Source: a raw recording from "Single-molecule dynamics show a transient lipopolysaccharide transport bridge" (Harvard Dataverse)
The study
The authors film single dye-labelled subunits of the LPS transport machine (LptA, B, C, D or E), which carries LPS from the inner to the outer membrane, in bacteria (live Escherichia coli, inferred). Other recordings in the collection use induced LptC variants, an LptC-LptA fusion or LpxC inhibition.

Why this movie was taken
It is one of many basic tracking recordings, made for each subunit. Cells are untreated and no stimulus is recorded. Grey shows LptC, the inner-membrane-anchored subunit; tag and dye are unknown, and the meaning of "3nm" in the file name is not explained. Cell outlines are not shown. TIRF lights only the cell side next to the coverslip. 150 frames, 0.10 s apart, 0 to 14.9 s, are the start of a 100 s recording. The field is a 30.7 µm square crop chosen for many spots, 0.080 µm per pixel after 2x enlargement, lightly smoothed, with a static background subtracted, fixed contrast (brightest objects saturate) and no bleach or drift correction. Spots can vanish by bleaching, blinking or leaving the lit zone; some may be dye on the glass. Brightness and spot counts cannot be compared between movies.

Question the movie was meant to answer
How do individual LptC molecules behave over time in untreated cells: do they move, and if so, how?

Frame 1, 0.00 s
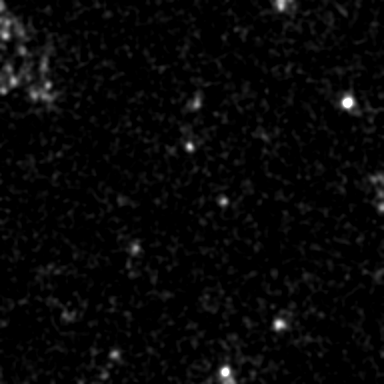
LptC is the inner-membrane anchor of a machine that carries newly made LPS across the periplasm of *E. coli*. From other work, LptB hydrolyses ATP to drive LPS out of the inner membrane through LptF and LptG. LptC's single transmembrane helix packs against that transporter, and its periplasmic domain passes LPS to LptA, which links to LptD and LptE in the outer membrane. The recording asks whether LptC wanders through the fluid inner membrane or is held still. An LptC joined to a complete bridge should be tethered to the outer membrane, where proteins barely move, whereas LptC free or in an unbridged LptBFG complex should diffuse, so motion could report assembly state.

At the start, sparse labelled LptC appears as roughly eight to ten separate spots, mostly compact and near the optical blur size, as expected for single molecules or small groups. One crowded patch several micrometres across, cut off at the field edge, probably marks one or more cells carrying many labelled copies. The two brightest spots, which saturate, could be several molecules together or dye on the glass. Without outlines, I cannot assign the isolated spots to cells, and one still frame cannot separate bound from mobile LptC, although a compact spot suggests little movement during the exposure.

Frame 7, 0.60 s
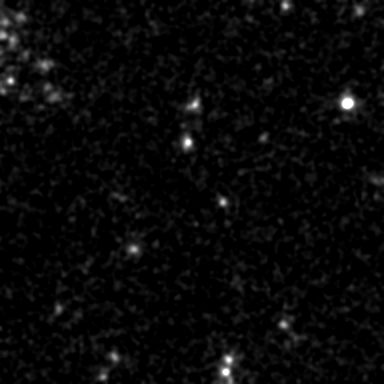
LptC is already showing different degrees of mobility. Several isolated spots stay within about 0.1 µm of where they began, whereas a freely diffusing inner-membrane protein (0.13-0.2 µm²/s on average for two examples in E. coli [PMC4276291]) would usually cover more than half a micrometre in 0.6 s. These molecules are probably held, perhaps by a bridge to the outer membrane, although dye stuck to the glass would look the same, especially the saturating, fixed spot.

Two other spots, one near the centre and one lower down, shift by about 0.3-0.4 µm and then stay near their new positions. This could be brief diffusion, or one molecule dimming as a close neighbour lights up, since both spots change brightness and sometimes look elongated.

In the crowded patch, at least four bright points keep their places within about 0.3 µm while others appear and vanish, so much of its changing pattern is copies switching on and off; overlap prevents tracking the rest. A new molecule lights up about 1 µm from the bright, fixed spot near the lower edge, by unblinking or entering the lit zone.

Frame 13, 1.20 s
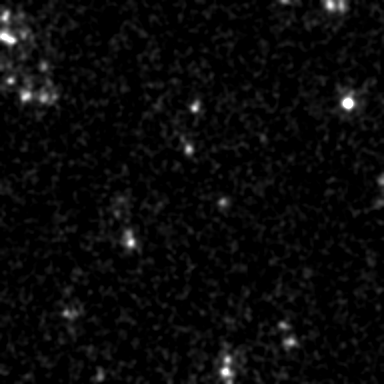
LptC keeps its mixed behaviour, now clearer where two molecules can be resolved. The central spot I described as shifting opens into two points about 0.8 µm apart, merges, then separates again to about 1 µm, ending with one bright point and a faint remnant. The lower spot left of centre similarly splits and closes up. This is probably two LptC copies in one cell, at least one moving through the inner membrane, so the earlier shift was partly a changing mixture of neighbours. Blinking among several fixed copies could still produce some of it.

Elsewhere, the isolated spot just below centre, the saturating spot and the bright lower pair hold position for the whole 0.6 s. The isolated spot also dims and recovers in place, so flicker alone need not mean movement. The steady positions fit LptC held by a bridge, or dye on the glass.

A molecule near the lower right appears beside a fixed neighbour, shifts roughly 0.5 µm and flickers. Near the upper edge, spots vanish and reappear too far apart to link safely.

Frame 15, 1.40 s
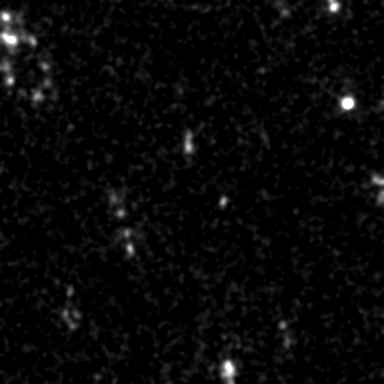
LptC molecules a micrometre apart are behaving differently, one held and one travelling. In the group left of centre, one point stays within about 0.1 µm while its partner moves steadily away, widening the gap from about 0.8 to 1.3 µm in 0.2 s. That roughly 0.5 µm shift is reasonable for diffusion in the inner membrane, perhaps LptC in an unbridged complex beside a tethered copy. Sample drift would have moved both. Farther up the group, dim signal smears, then a compact point appears, which could be fast motion within an exposure or blinking.

The central pair now points the other way: both positions persist about 0.9 µm apart while their brightness changes, so my earlier reading of movement there is weakened. The separate spot above it vanishes; a jump of over 2 µm in 0.1 s is too fast for a membrane protein, so it probably blinked, bleached or left the lit zone.

The bright lower pair, which I called fixed, becomes one point midway between, suggesting movement, though overlap clouds this. The isolated and saturating spots stay put.

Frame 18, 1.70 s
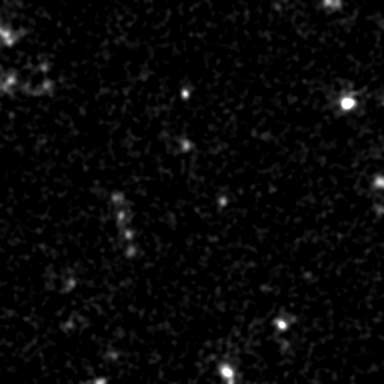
Over this 0.3 s LptC looks more held than mobile. Left of centre, four molecules now resolve as a line about 4.4 µm long, roughly 1.4-1.6 µm apart, each staying within about 0.3 µm. They may lie along one long cell or two end to end. The partner I described as travelling away has stopped near 0.7 µm from its 1.20 s position, so a short diffusive run that ends in a held state is the simplest reading; blinking among several close copies remains possible.

In the crowded patch, two points at its inner side also stay nearly put while others dim or vanish, as expected for fixed copies with blinking dyes.

Above the central pair, a molecule lights up about 1.5 µm from where the earlier one vanished. A dim point was already lit near that place at 1.10 s together with the earlier molecule, so this is probably a separate copy. It then shifts about 0.4 µm in 0.2 s, plausible for inner-membrane diffusion. At lower right, one point brightens in place as its neighbour fades. Another molecule lights up at the lower edge. The isolated and saturating spots remain fixed.

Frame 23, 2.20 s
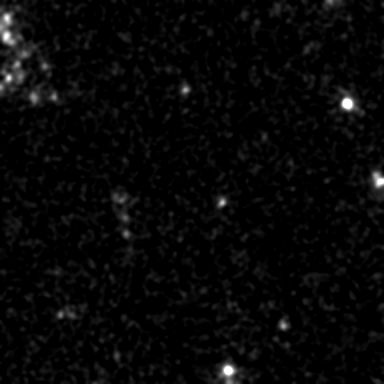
LptC again combines held copies with possible movers, and recurring positions now argue more strongly for blinking in place. In the crowded patch, one inner-side molecule stays within about 0.2 µm in every frame, while its neighbour goes dark after 1.70 s and points appear about 1 µm farther along the edge. One of these then holds for 0.3 s. A diffusive step or unblinking of other copies could explain the change.

Left of centre, the line's sites fade and relight within about 0.3 µm, as expected for slow or tethered LptC. The molecule above the central pair also blinks off and returns about 0.3 µm away, whereas the pair itself fades out, probably by bleaching or blinking.

At lower left, a spot shifts roughly 0.5 µm in 0.1 s, broadens, then resolves into two points, compatible with mobile LptC or overlapping copies. The isolated and saturating spots remain fixed.

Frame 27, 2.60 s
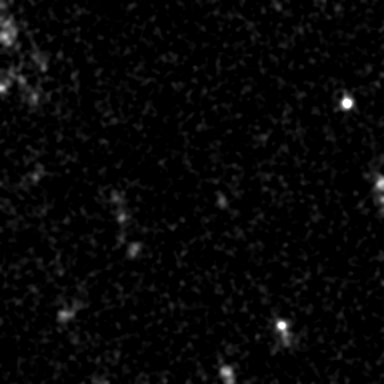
LptC mostly stays put over this 0.4 s, and most of what changes is which copies are emitting. Left of centre, a molecule relights at the lower end of the line, about where one sat before, and stays within about 0.3 µm for four frames while the site next to it fades. At lower left, two points about 0.8 µm apart stay lit together; one brightens strongly at its own site while the other dims, so these are two slowly moving or held copies rather than one molecule stepping between places. In the crowded patch, two molecules keep their sites within about 0.3 µm while a neighbour disappears.

The bright spot at the lower edge dims over several frames, then looks elongated because a steadily lit neighbour about 0.8 µm away is exposed. This suggests several dyes switching off one after another, though it does not separate LptC from dye on the glass. A general focus loss is unlikely, because the lower-right molecule brightens almost in place and the other saturating spot is unchanged. The isolated spot fades without moving.

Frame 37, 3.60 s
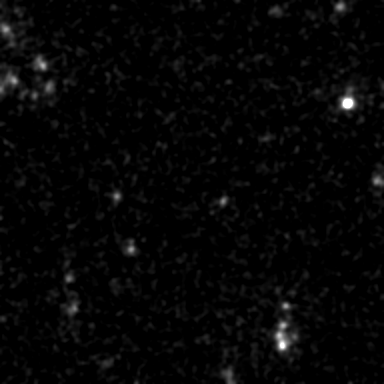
The lower-right LptC cluster now behaves like several copies sharing one cell, lighting up one after another. The molecule I described as brightening in place gives way to a file of four points spanning about 3 µm, a plausible E. coli cell length. A point resolved by 2.90 s stays within about 0.4 µm to 3.60 s. From 3.30 s another lights about 0.9 µm beyond it while the first is still lit, so the file grows by a separate copy appearing rather than by one molecule travelling, and each then keeps its place. The uppermost point likewise holds from 3.30 s. Copies held at several sites along one inner membrane would look like this.

Left of centre, LptC favours fixed, blinking copies. The upper molecule stays within about 0.4 µm for the whole second, while two lower sites 1.6 µm apart are lit together at 2.80 and 3.00 s and then alternate, so their switching need not be hopping.

A new molecule near the upper edge holds for about 0.5 s. The isolated spot I reported fading persists in place, so that was flicker.

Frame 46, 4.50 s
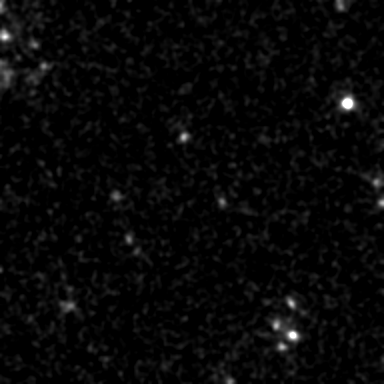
LptC is mostly held over this 0.9 s, with slower displacements alongside. In the lower-right cluster, a flank copy stays within about 0.3 µm from 3.80 s while brightening strongly, and the lowest copy keeps the site where it lit up, both as expected for anchored molecules. These points now spread more than 1 µm sideways, so my single-file, one-cell reading is doubtful; two adjacent cells are possible.

In the crowded patch, one LptC copy holds within about 0.2 µm until 4.20 s, dims, then relights at that site by 4.50 s, indicating blinking of a confined molecule. Its inner neighbour holds, then vanishes.

Left of centre, a copy still until 3.90 s shifts about 0.7 µm toward the upper molecule by 4.40 s. Slow diffusion or release from a tether could do this, but a faint point appears near its old site by 4.50 s, so alternating neighbours are also plausible. The upper molecule stays put, excluding drift.

The isolated and saturating spots remain fixed.

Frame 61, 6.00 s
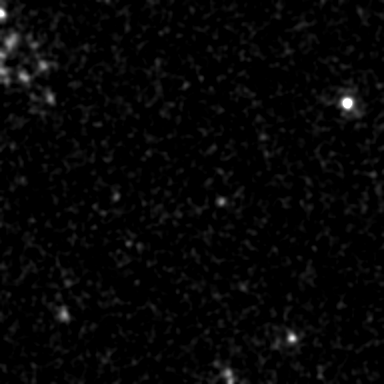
LptC still mostly holds position, and the main losses look like dyes switching off rather than molecules travelling away. In the lower-right cluster, the upper copy disappears by 5.00 s, and the lowest copy and the one on the flank opposite the brightest go by 6.00 s, while the brightest dims within about 0.3 µm of its site. The lowest is dark at 4.80 s but relights in place at 5.00 s, the blinking expected of a confined molecule. The steady saturating spot argues against general focus loss.

Left of centre, the old lower site is lit again at 4.80 and 5.00 s, so I now favour alternating neighbours over tether release, and the upper copy keeps within about 0.2 µm until 6.00 s. One copy in the crowded patch keeps its site throughout. At lower left, two sites about 1 µm apart are lit together at 5.20 s and again at 5.50-5.60 s, then only one persists and brightens, so these are also separate copies.

Real movement is better supported above the isolated spot. A compact signal shifts nearly 1 µm between 4.70 and 4.90 s, passing through an intermediate position, then holds until 5.20 s. A brief inner-membrane run that ends held would do this, though several close copies lighting in turn could mimic it. Another copy lights about 3 µm away by 5.10 s; both are dark by 5.80 s.

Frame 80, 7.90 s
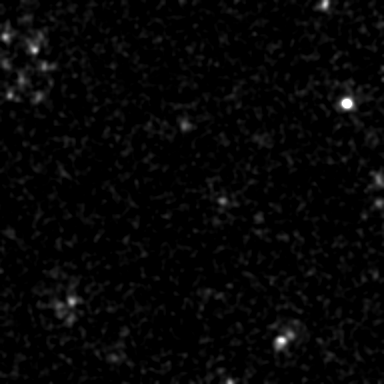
LptC's strongest pattern now is confinement that outlasts the dye's flicker, as expected for copies anchored through a bridge to the outer membrane. In the crowded patch, one copy stays within about 0.2 µm for 1.9 s, whereas free inner-membrane diffusion should carry it about 1 µm. At the right edge, a copy holds almost equally still from 6.60 s while another, about 2 µm away, goes dark and relights in place. Above the isolated spot, two sites 3 µm apart light in turn; the second holds from 7.30 s. Dye on the glass could also stay fixed.

The lower-right copy goes dark by 7.00 s. By 7.90 s, one point lies near its old site and another 0.8 µm away, suggesting alternating copies rather than hopping. At lower left, dim points scatter over roughly 4 µm.

Near the lower edge, LptC gives one of its clearest signs of movement. After two overlapping points at 7.00 s, a single spot moves along by about 0.7 µm between 7.20 and 7.80 s and then goes dark. It stays as compact as a stationary molecule at each step, which two alternating neighbours would not, so slow inner-membrane diffusion is likely. The upper left-of-centre copy shifts about 0.6 µm between 6.20 and 6.80 s and then goes dark, by bleaching, blinking or moving out of the lit zone.

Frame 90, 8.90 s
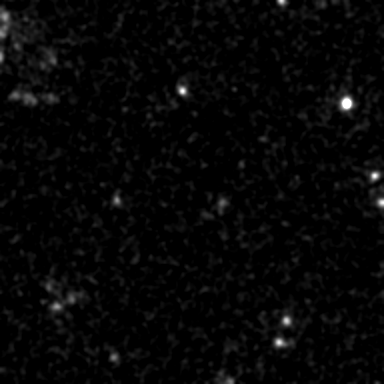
LptC's fixed-copy reading gains its best support so far above the isolated spot: the two sites 3 µm apart, which had lit in turn, are both lit at 8.40 s. They are therefore separate molecules, not one hopping, and the upper relights at 8.70 s within about 0.3 µm. Near the lower edge at left, a copy seen at 8.20 s goes dark, then returns almost in place by 8.90 s. One of the right-edge pair does the same. This suggests confinement that persists through dark periods, as bridge-tethered LptC or dye on glass would give.

At lower right, a copy lights about 1.6 µm from the bright one by 8.40 s and holds within 0.1 µm. Its former neighbour would need to cover roughly 1.4 µm in 0.2 s, so another copy unblinking is likelier.

In the crowded patch, one point moves progressively along the lower flank, about 0.9 µm between 8.00 and 8.40 s, broadening on the way, then sharpens and stops before fading. That suits a mobile LptC in the inner membrane that then slows, though neighbours lighting in sequence remain possible. Nearby, the patch's inner copy holds its site. The isolated and saturating spots stay fixed.

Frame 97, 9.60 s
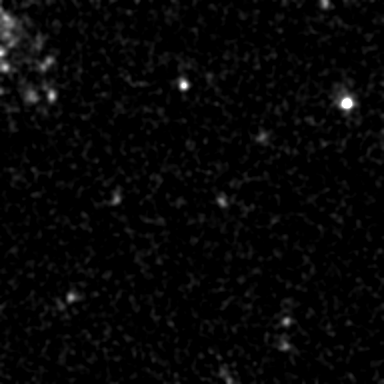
LptC remains mostly confined, with one slow shift that drift cannot explain. At lower right, one copy stays within about 0.1 µm while its partner, 1.7 µm away, ends about 0.5 µm from its start: it shifts by 9.00 s, holds to 9.40 s, then shifts again. Slow diffusion in the inner membrane is plausible, but its initial elongation also allows two overlapping copies.

At lower left, two points 1.4 µm apart are lit together and nearly still until 9.40 s, before one fades, so the earlier scatter now looks more like several held copies. The crowded patch's dim signal resolves into two points about 1.7 µm apart near earlier sites. Both are lit at 9.50 and 9.60 s as the brighter one switches, favouring neighbours over one hopping molecule.

The right-edge pair fades in place by 9.20 s. Near-simultaneous loss could be chance blinking or bleaching, or one cell leaving the lit zone. Between the crowded patch and saturating spot, a copy dims, then recovers about 0.5 µm away, possibly slow movement or a neighbour.

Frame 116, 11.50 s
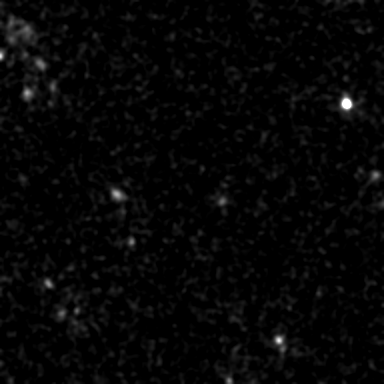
LptC's apparent shifts again look more like fixed neighbours taking turns than molecules travelling. At the upper edge, signal moves about 0.8 µm to a new site, but both sites are lit together at 10.20 s, and the second then holds within about 0.2 µm until 11.20 s. Left of centre, the upper copy stays within about 0.4 µm for 1.9 s while copies farther down the line relight; three are lit together at 11.20 s, so these are separate molecules. The lowest then shifts about 0.6 µm, perhaps slow inner-membrane diffusion.

At lower right, both copies are dark by 9.90 s. A bright one appears by 10.60 s, about 0.7 µm from the nearer old site, and stays almost still. A moved copy or a third one could explain this.

A right-edge copy lights at 9.90 s, darkens, and returns in place by 11.50 s, so blinking is now likelier than its cell leaving the lit zone. The isolated and saturating spots remain fixed.

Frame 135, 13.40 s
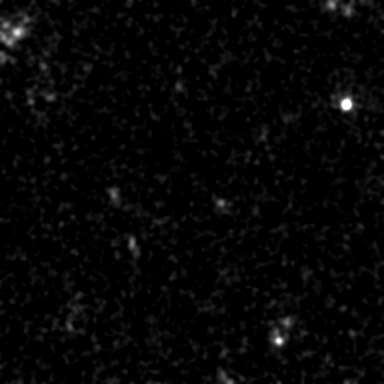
LptC still divides into many confined copies and a few possible movers. At lower right, the bright copy stays within about 0.1 µm for all 1.9 s. By 12.10 s a second is lit about 1.7 µm away; it strays up to about 0.5 µm while dim around 13.00-13.30 s and returns by 13.40 s, so it is probably confined too, if less tightly.

Left of centre, the upper copy remains within about 0.3 µm, while one farther down fades, then relights almost in place by 12.80 s. This recurrence fits tethered LptC with a blinking dye, though dye on the glass remains possible.

At the right edge, several copies light rather than one travelling: two points about 1.9 µm apart are lit together at 11.70 s, and two about 0.9 µm apart at 12.40-12.50 s, after which one persists to 12.70 s only about 0.5 µm from the first position. In the crowded patch, a point shifts about 0.4 µm by 12.80 s, slow enough for restricted motion or overlapping neighbours. The steady saturating spot excludes drift.

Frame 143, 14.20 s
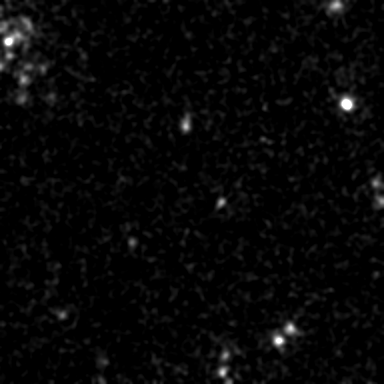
LptC copies at the right edge again show up as separate neighbours: two sites about 1.5 µm apart are lit together at 13.70, 14.10 and 14.20 s. Near the lower edge, another pair about 1.1-1.3 µm apart stays lit and nearly still from 13.70 s, close to where two points were lit together at 0.60-1.20 s. Above the isolated spot, a copy brightens and remains within about 0.3 µm until 14.20 s. Left of centre, the upper copy shifts about 0.3 µm before going dark after 14.00 s, while the lower persists, as expected for blinking, confined LptC.

At lower right, a third copy is now resolved. It is lit between the other two at 13.80 and 14.00 s, about 0.5-0.7 µm from the bright one, so at least three molecules share this small area.

Slow movement remains possible. The bright lower-right copy holds while its other partner ends about 0.6 µm from its start. Along the crowded patch's lower flank, a dim point shifts about 0.6 µm after 13.90 s as more copies light up. Both suit restricted inner-membrane diffusion, though overlapping neighbours could mimic it. At lower left, a 1 µm change within 0.2 s is more likely a second copy lighting than ordinary diffusion.

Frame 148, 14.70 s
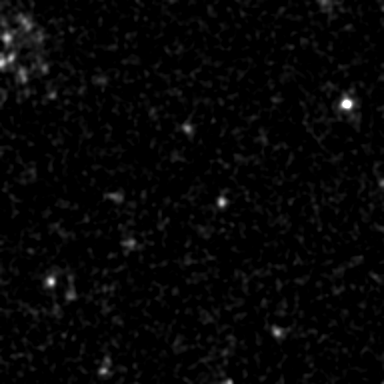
The lower-right LptC copies change which of them is lit rather than clearly moving. Both main copies remain near their sites at 14.30 s, the brighter one dimming; at 14.40 s three weak points are lit together, and by 14.60 s only one is bright, which at 14.70 s lies about 0.7 µm from the brighter copy's old site. A third copy was already lit there beside the bright one at 13.80 and 14.00 s, so the bright copy switching off as its neighbour relights explains the change without any release from a bridge. The isolated and saturating spots stay fixed, so neither drift nor a general focus loss is involved. A molecule freed to diffuse cannot be excluded, but nothing here requires it.

Elsewhere confinement prevails. Above the isolated spot, a copy goes dark at 14.40 s and relights within about 0.3 µm. At lower left, a new copy lights about 2.5 µm from the existing one while that is still lit, so they are separate molecules, and it then holds still. The lower-edge pair fades without visibly travelling.

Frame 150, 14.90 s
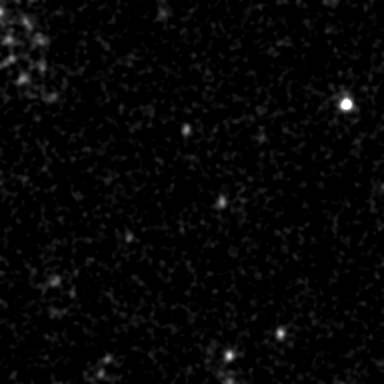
LptC ends as it mostly behaved: held, with its dye flickering. The lower-right copy stays within about 0.4 µm of its site over these 0.2 s, a confined molecule taking its turn to be lit among close neighbours.

Near the lower edge, a copy lights up at 14.80 s about 2 µm from one still emitting, then brightens almost in place. These are separate molecules, not one hopping. Left of centre, the upper copy fades in place, while the lower, dim, appears about 0.5 µm away by 14.90 s, possibly a short diffusive step or a neighbour. The lower-left copy dims with a shift of about 0.3 µm. The isolated and saturating spots hold.

Across the movie, confinement lasting from a second to many seconds, with occasional submicrometre runs, fits many trackable LptC copies being anchored, perhaps through LptA bridges to the outer membrane, with a minority diffusing. Many other points last only 0.1-0.2 s, and those could be blinking or mobile. Without outlines or a bridge-disrupted comparison, this movie cannot prove tethering or exclude dye on the glass.

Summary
LptC anchors the LPS-transport machine in the inner membrane. From other work, LptB₂FG uses ATP to extract LPS, and LptC passes it to LptA, which bridges to LptD and LptE in the outer membrane. Bridged LptC should therefore be nearly immobile, while unbridged LptC should diffuse.

Most LptC copies that stay lit long enough to follow stayed put. The isolated copy and the saturating spot remained within about 0.2 µm from 0 to 14.9 s, and one site in the crowded patch was lit in place throughout; the rest of that patch could not be tracked reliably. Left of centre, four copies resolved in a line at 1.70 s, and the upper site was lit, with dark gaps, until about 14 s. Much apparent motion proved to be separate neighbours, because both sites lit together: above the isolated copy (8.40 s), at the right edge (11.7 and 13.7 s) and in the lower-right cluster (3.3-3.6 and 13.8-14.0 s). The better candidates for real movement are compact signals passing through intermediate positions: left of centre (1.2-1.5 s, about 0.7 µm while its neighbour stayed), above the isolated copy (4.7-4.9 s, about 1 µm), near the lower edge (7.2-7.8 s, about 0.7 µm) and along the crowded patch's flank (8.0-8.4 s, about 0.9 µm).

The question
The movie answers this partly. Among non-permanent points outside the crowded patch that could be followed for at least 0.8 s, 28 of 39 ended within 0.4 µm of their start, less than free inner-membrane diffusion would usually give (0.13-0.2 µm²/s for two other proteins [PMC4276291]). The clearest held copies are at lower right (10.6-13.4 s) and left of centre (2.9-6.0 s); the isolated copy also holds (0.00, 1.70, 6.00, 11.50 and 14.90 s frames), but its uninterrupted emission makes dye on glass a real alternative. The other 11 went farther, some through neighbours being confused and some probably by moving and then stopping. In a companion LptD recording, the 14 such points all ended within 0.4 µm, so LptC is more varied than an outer-membrane partner. Most points here last only 0.1-0.2 s, and fast molecules may blur away, so the mobile fraction and diffusion rate remain unknown. The stillness fits tethering through the bridge but does not prove it; another inner-membrane protein, TonB, is confined to about 0.27 µm [PMC5147803], and TolA slows when colicin links it to the outer membrane [PMC5852019].

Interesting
First, LptC sites left of centre outlast dark periods, relighting within about 0.3-0.4 µm over roughly 12 s. Bridges could last this long, or copies could be replaced at a preferred site. I am moderately sure of the recurrence, but not of its cause. Slow time-lapse with a photostable dye, LptA depletion and dye-only controls would test it.

Second, some LptC copies seem to run 0.7-1 µm and then halt, as at 1.2-1.5 s left of centre, where a compact signal travels and then holds near its last position. This could be a free complex being captured by a bridge, or simply a slow patch of membrane. Confidence is low to moderate, since only a few such runs occur and some end in darkness. Sparser labelling, faster imaging and counting runs with and without bridge disruption would help.

Third, several copies sit 1.4-1.6 µm apart in a line about 4.4 µm long, suggesting separate transport sites along one cell or two end to end. Even spacing could be chance, so confidence is low. Cell outlines and spacing statistics against random placement, with a second Lpt subunit labelled, would test it.

